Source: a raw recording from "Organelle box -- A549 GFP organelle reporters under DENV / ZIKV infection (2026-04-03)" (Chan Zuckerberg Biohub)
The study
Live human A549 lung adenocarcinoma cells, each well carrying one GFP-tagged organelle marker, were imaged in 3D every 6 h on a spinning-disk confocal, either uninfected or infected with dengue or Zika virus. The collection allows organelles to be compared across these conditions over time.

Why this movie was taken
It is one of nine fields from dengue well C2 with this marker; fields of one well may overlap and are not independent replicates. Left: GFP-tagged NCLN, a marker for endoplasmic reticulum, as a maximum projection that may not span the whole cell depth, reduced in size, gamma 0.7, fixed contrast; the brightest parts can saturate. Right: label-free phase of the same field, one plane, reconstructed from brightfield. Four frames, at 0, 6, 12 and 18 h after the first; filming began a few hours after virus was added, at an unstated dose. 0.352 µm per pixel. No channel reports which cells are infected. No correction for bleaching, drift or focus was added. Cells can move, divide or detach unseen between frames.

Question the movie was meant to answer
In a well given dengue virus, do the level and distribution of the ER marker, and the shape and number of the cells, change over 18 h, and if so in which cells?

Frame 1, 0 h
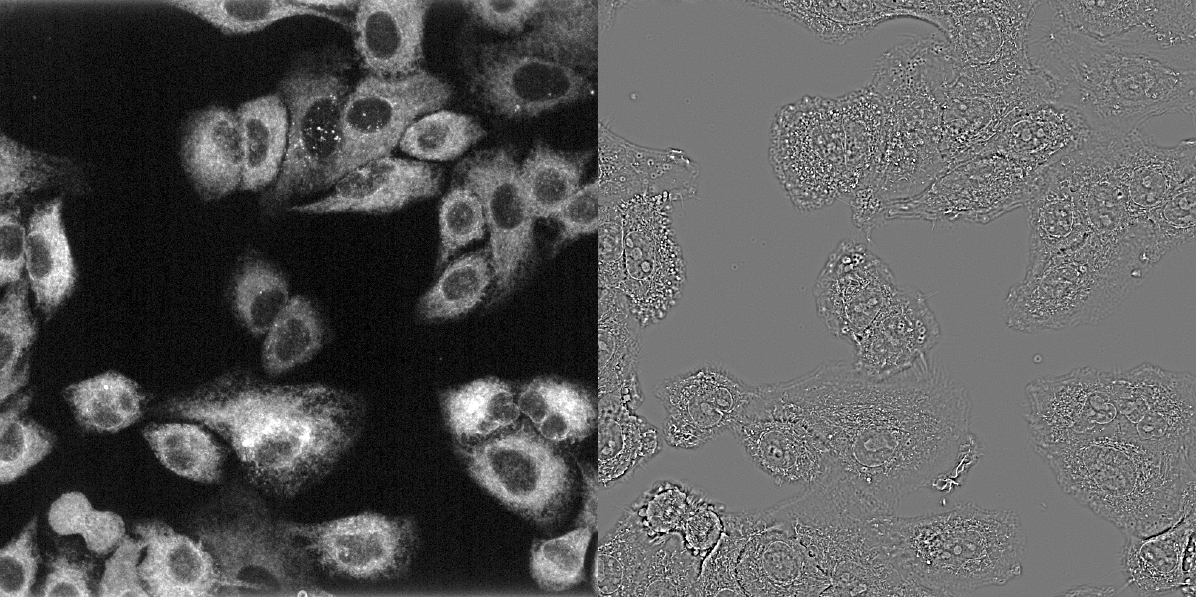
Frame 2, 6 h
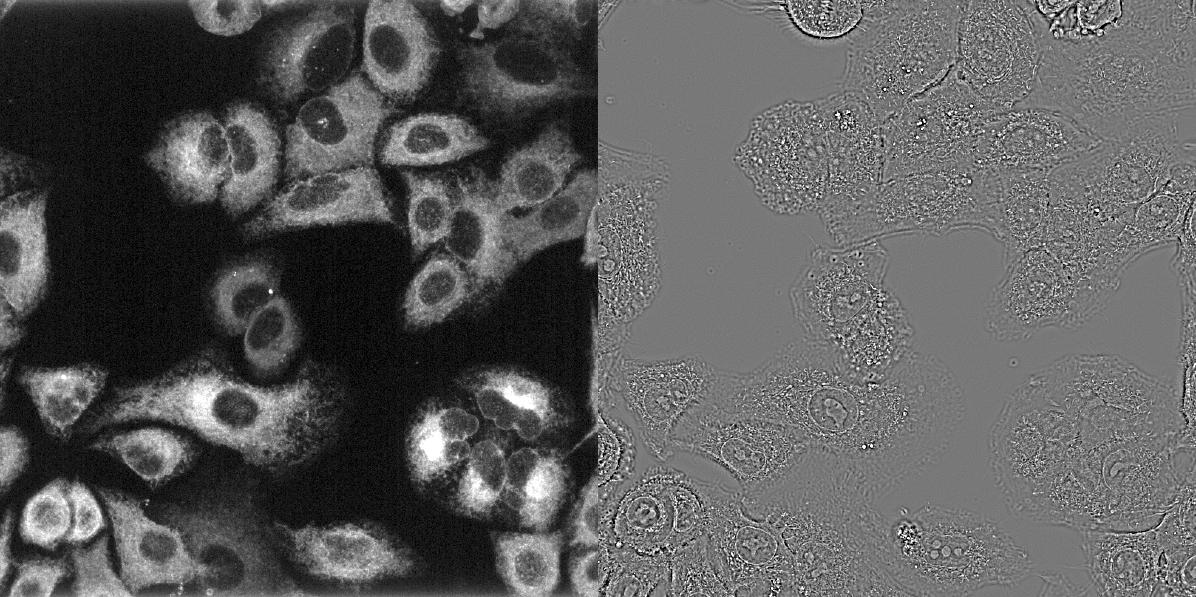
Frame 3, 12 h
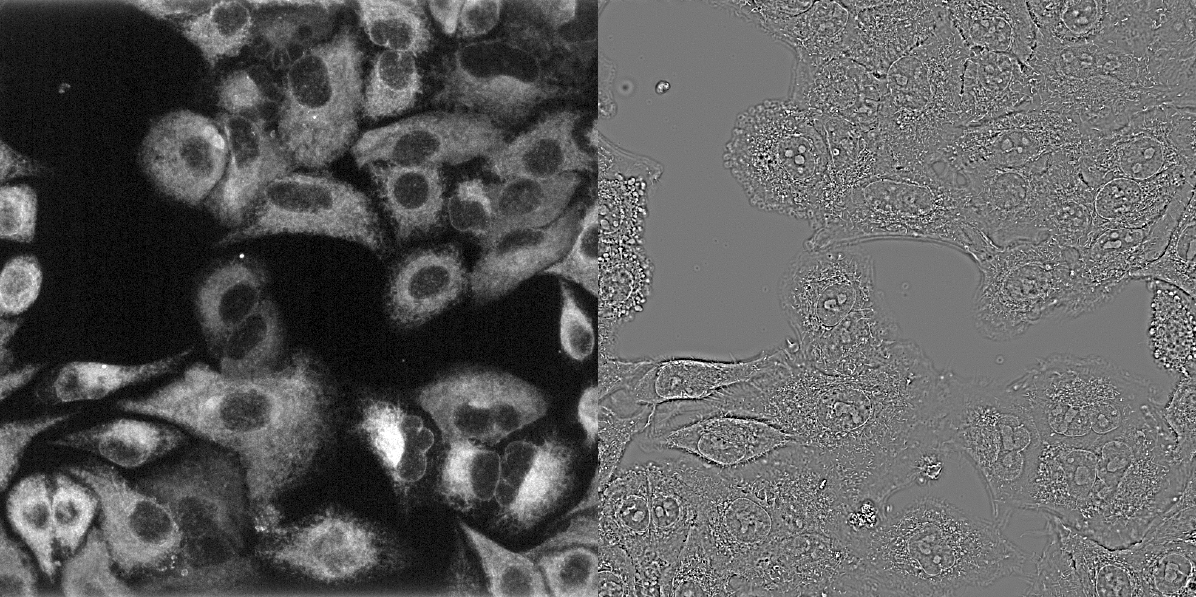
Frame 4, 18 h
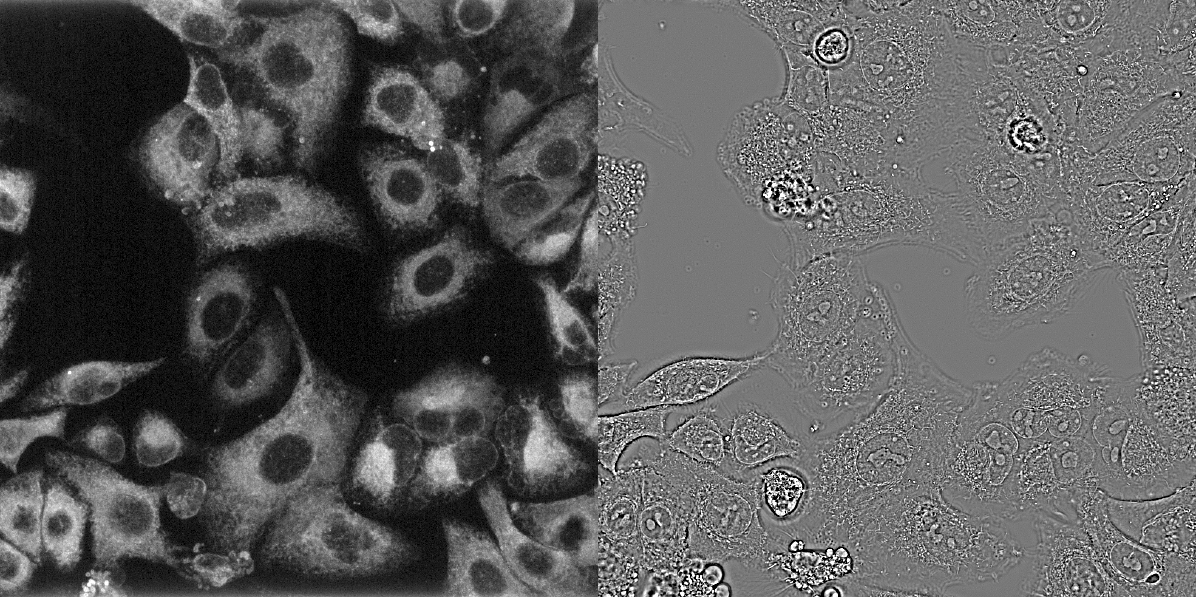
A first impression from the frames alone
ER moves to one side of a nucleus that is still oval, and the nucleus indents and becomes lobed afterwards. Frames: NCLN rings the nucleus almost evenly at 0 h and is strongly one-sided at 6 h while the nucleus is still a smooth oval. It is a wedge at an indentation at 12 h, and a compact mass beside a lobed nucleus at 18 h. This is the only cell where the order of ER packing and nuclear deformation can be read, and it argues against packing being just a by-product of a nucleus already misshapen by faulty mitosis. Known: flaviviruses build replication membranes from perinuclear ER, and crowded centrosomal organelles or cytoskeletal cages can dent nuclei. Inference: a growing juxtanuclear membrane mass, or the microtubule or filament cage around it, may deform the nucleus.

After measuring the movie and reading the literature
ER gathers beside one nucleus before it dents
In one faint cell in a dengue-treated well, the endoplasmic reticulum was mostly on one side of a smooth oval nucleus six hours before a shallow dent was seen on that side, but the strongly lobed nucleus at 18 h may belong to a daughter cell, because a matching second cell is seen beside it by then.

What could not be tested comes first: no channel shows infection or DNA, frames are 6 h apart, and GFP is a projection. Infection, division and mechanical cause are inferred.

Dengue virus builds replication membranes from ER near the nucleus (established). Does ER pack beside a normal nucleus and dent it, or does packing accompany nuclei misshapen by faulty division?

The reader's cell can be followed by position. At 0 h its nucleus is oval (solidity 0.97) with ER all round, already 2.8 times brighter on the left. At 6 h it is still oval by hand tracing (0.97) while ER brightness differs 5.7-fold around it. At 12 h there is a shallow notch on the ER-dense side (0.91), in a nucleus with visible nucleoli, so in interphase. At 18 h it is lobed (0.83) with ER in the hollow. Tracing was not blind, and an automatic outline that leaks reads 0.91 already at 6 h. Projection of ER over the nucleus edge could add to the notch. So ER shift before a dent is held in 1 cell, over one step.

The lobing step is doubtful. By 18 h the traced nucleus has shrunk from 288 to 159 µm², and about 27 µm away is a second dim cell with its own ER mass and lobes, not there at 12 h. Crude GFP totals are 1055 before and 1041 for the pair. An unseen division, one of the reader's refuting conditions, is the simplest reading. Another dim, oval, one-sided cell at 6 h is also replaced by two ER masses with clustered lobes at 12 h.

Other evidence cuts against ER packing as sufficient. A main-movie cell keeps one-sided ER and an oval nucleus from 12 to 18 h, and a DENV_8 cell does so from 6 to 12 h before flattening at 18 h. So 1 of 3 followed cells dented in its first step.

Strong ER asymmetry is commoner in dengue detections (24/261) than uninfected (2/184), Zika 4/118, but these repeat cells from one dengue well. Irregular nuclei are as common without virus (75/184 against 98/261), and asymmetry correlates with irregularity there at 0-6 h too.

Perinuclear ER convergence in flavivirus infection is published, in one study independent of microtubules, against the proposed cage. Only the order relative to denting is not found in print, and it rests on one cell. Verdict: a weak lead, half confirmed; dense imaging with DNA and infection labels would settle it.

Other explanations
1. Interphase mechanical denting to 18 h without division. For: dense ER sits in the notch at 12 and 18 h; DENV_8 cell flattened beside its mass at 18 h with no obvious sister. Against: area drop and second ER-mass cell in the main movie; the DENV_8 automatic solidity of 0.78 comes from a ragged outline and phase shows a mostly oval nucleus. About 20% for the whole sequence.
2. Neighbour moved in or was swapped. For: crowded moving island, 6 h gaps. Against: similar dimness and summed GFP. About 20%.
3. Projection: ER over or under the nucleus edge makes a false notch, or a tilted nucleus changes outline and area. For: GFP is a maximum projection of possibly partial depth. Against: a phase arc partly follows the notch. About 20% for the 12 h notch.
4. Ordinary A549 irregularity or cell migration moving both ER and nucleus. For: low solidity is as common in uninfected (75/184) as dengue detections (98/261); an uninfected cell shows an ER-filled notch; asymmetry and irregularity correlate there too. Against: R>=0.3 with solidity <0.93 in 0/184 uninfected, 11/261 dengue and 2/118 Zika detections, with an outliner that leaks. About 25% for the notch.
5. Bleaching, drift, saturation: do not explain local one-sided ER; ring saturation zero.
Percentages are judgements and overlap.

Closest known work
Nearest: PMC10754076 (opened as passages). Live superresolution imaging of ZIKV-infected cells; ER clusters grow, merge and converge into a perinuclear compartment of 50-300 µm² with dsRNA and NS proteins, independent of microtubules and actin. Same: ER becoming a dense mass beside the nucleus. Left as new: only the order of ER shift before a shallow nuclear dent, in 1 cell of presumed but untested infection. It weakens the microtubule-cage idea.
PMC9640912 (opened as passages): live DENV reporter; perinuclear ER signal rises over about 20 h with infection. No nuclear-shape order in passages seen.
PMC7708840 (opened as passages): ZIKV makes a dense perinuclear ER crescent with dsRNA. No nuclear-shape order in passages seen.
PMC12968617 (opened as passages): DENV-2 compacts vimentin near the nucleus in U2OS cells; a possible cage, no nuclear dent in passages seen.
PMC8699624 (opened as passages): ZIKV viroplasm is a toroid needing microtubules, in tension with PMC10754076. A search of its text for kidney, indent, deform and similar words found no match.
PMC3447744 (search opening only): cytomegalovirus kidney-shaped nucleus round a juxtanuclear compartment; different virus.
PMC5180086 and PMC5303270 (search openings only): ZIKV abnormal mitosis or spindle positioning, relevant to the division rival.

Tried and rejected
- Automatic outlining from the ER hole: usable for static ER asymmetry, but leaks where ER is dim; its solidity is not a fair infected/uninfected test, and it finds irregular nuclei equally often in both.
- Using DENV_8 as a clear repeat: dropped. The 18 h outline is ragged, phase looks mostly oval, and the nucleus may have been creased at 0 h.
- 'Only cell where the order can be read': not supported; other cells show one-sided ER with an oval nucleus, including one that did not dent in 6 h.
- Division between 0 and 6 h: disfavoured by steady area and the speck.
- Saturation: none in the ring.
Only one Zika field was opened.

